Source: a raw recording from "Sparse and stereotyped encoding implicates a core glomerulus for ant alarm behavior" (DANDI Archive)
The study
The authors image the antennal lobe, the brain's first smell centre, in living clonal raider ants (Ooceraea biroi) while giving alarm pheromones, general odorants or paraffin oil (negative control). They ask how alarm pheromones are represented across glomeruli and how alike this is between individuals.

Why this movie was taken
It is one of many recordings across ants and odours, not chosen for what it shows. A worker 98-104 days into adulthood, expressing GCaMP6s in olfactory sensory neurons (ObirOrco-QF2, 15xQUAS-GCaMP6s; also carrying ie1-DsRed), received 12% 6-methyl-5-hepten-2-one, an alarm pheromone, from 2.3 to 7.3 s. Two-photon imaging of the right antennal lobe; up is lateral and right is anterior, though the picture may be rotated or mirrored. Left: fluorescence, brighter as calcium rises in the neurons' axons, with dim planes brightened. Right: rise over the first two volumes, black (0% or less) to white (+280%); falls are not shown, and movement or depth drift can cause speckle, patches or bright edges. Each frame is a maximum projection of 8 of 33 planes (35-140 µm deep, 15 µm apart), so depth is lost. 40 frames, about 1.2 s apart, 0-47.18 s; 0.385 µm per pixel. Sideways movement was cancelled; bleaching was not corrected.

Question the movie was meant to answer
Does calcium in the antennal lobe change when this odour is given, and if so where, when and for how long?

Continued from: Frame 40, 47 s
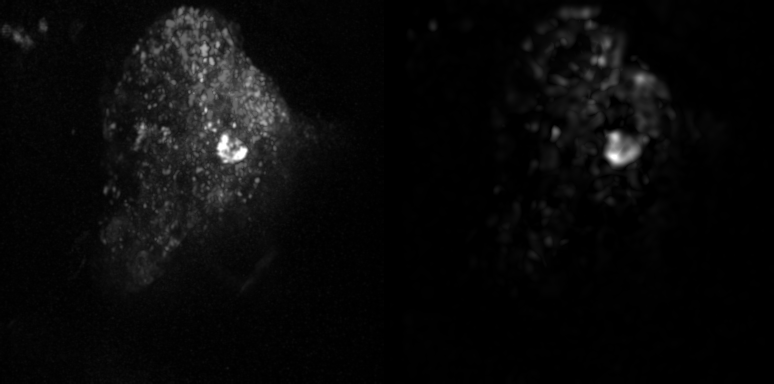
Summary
Olfactory sensory neurons carry odour information from the antenna to glomeruli in the antennal lobe. In insects generally, axons sharing a receptor type converge on one glomerulus, and their spikes let calcium into the terminals, which GCaMP6s reports. Before the odour the axons show only resting fluorescence. By 4-5 s, soon after the ketone arrives at 2.3 s, one compact terminal field anterior of the lobe's centre begins to brighten. It climbs most between 6 and 8.5 s, to about 150% above baseline just after odour offset at 7.3 s, and stays raised until recording ends at 47 s. Its strength swings, notably at 16, 33, 36 and 47 s, mostly when grains rearrange or weak rises elsewhere change, so these swings probably reflect depth shifts more than firing; a slower rise to 41 s is less easily dismissed. Its brightest edge often exceeds the range of the rise map. Other rises mostly come and go with brain position, and the 27 s volume contains a jerk. At 30 and 35 s most of them disappear while the central field, about 10 µm across, stays 90-110% above baseline. Ongoing firing, lingering ketone or slow calcium clearance could sustain it.

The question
Yes for one place. Calcium clearly rises in one glomerulus-sized field anterior of the lobe's centre, starting by 4-5 s and lasting about 40 s after the odour. The resting field at 0 s, the early rise at 5 s and the isolated response at 30 and 35 s show this best. A second trial of the same ketone in this ant raises the same field again, more slowly, and it stays raised to the end; two other ants given it each show one compact, long-lasting field. In this ant 4-methyl-3-hexanol leaves the field silent and drives two others instead, so the response is selective between these two odours. The onset is somewhat uncertain because the same place brightened slightly during a shift at 1 s, and the end lies beyond the recording. The medial and anterior-lateral rises are not convincing, because they follow movement, and a curved posterior-lateral patch, steady from 18 to 29 s, vanishes when the brain settles at 30 s. Weak, brief or inhibitory responses could be missed, as could glomeruli between the sampled planes. I did not compare a paraffin oil trial.

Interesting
1. The receptor terminals stay active long after a five-second pulse. In the same ant the two fields driven by the alcohol mostly fade within about 30 s, so the sensor's slow decay alone cannot explain the ketone's persistence. It could extend an alarm signal, or reflect ketone held on the antenna or slow calcium clearance. Persistence is fairly certain, its cause is not. Antennal recordings with measured odour clearance, plus longer imaging with a calcium-insensitive reference, would separate these.

2. The responding axons often form a curved rim around a dimmer core (28, 36, 47 s), and at 38 s clumps fill the core. Receptor axons may end mainly in an outer layer, as those from honeybee basiconic sensilla do (PMC4148592), leaving the core to other neurons. I am moderately unsure, because the view changes with depth. Fine optical sections with synaptic and projection-neuron labels would test it.

3. The brain moves markedly from 6 s, during the odour, with one of its largest shifts at 7 s, and jerks at 27 s. The ant may be reacting to the alarm pheromone, but a shift at 1 s preceded it, so confidence is low. Filming the body across repeated ketone and paraffin oil trials would tell.

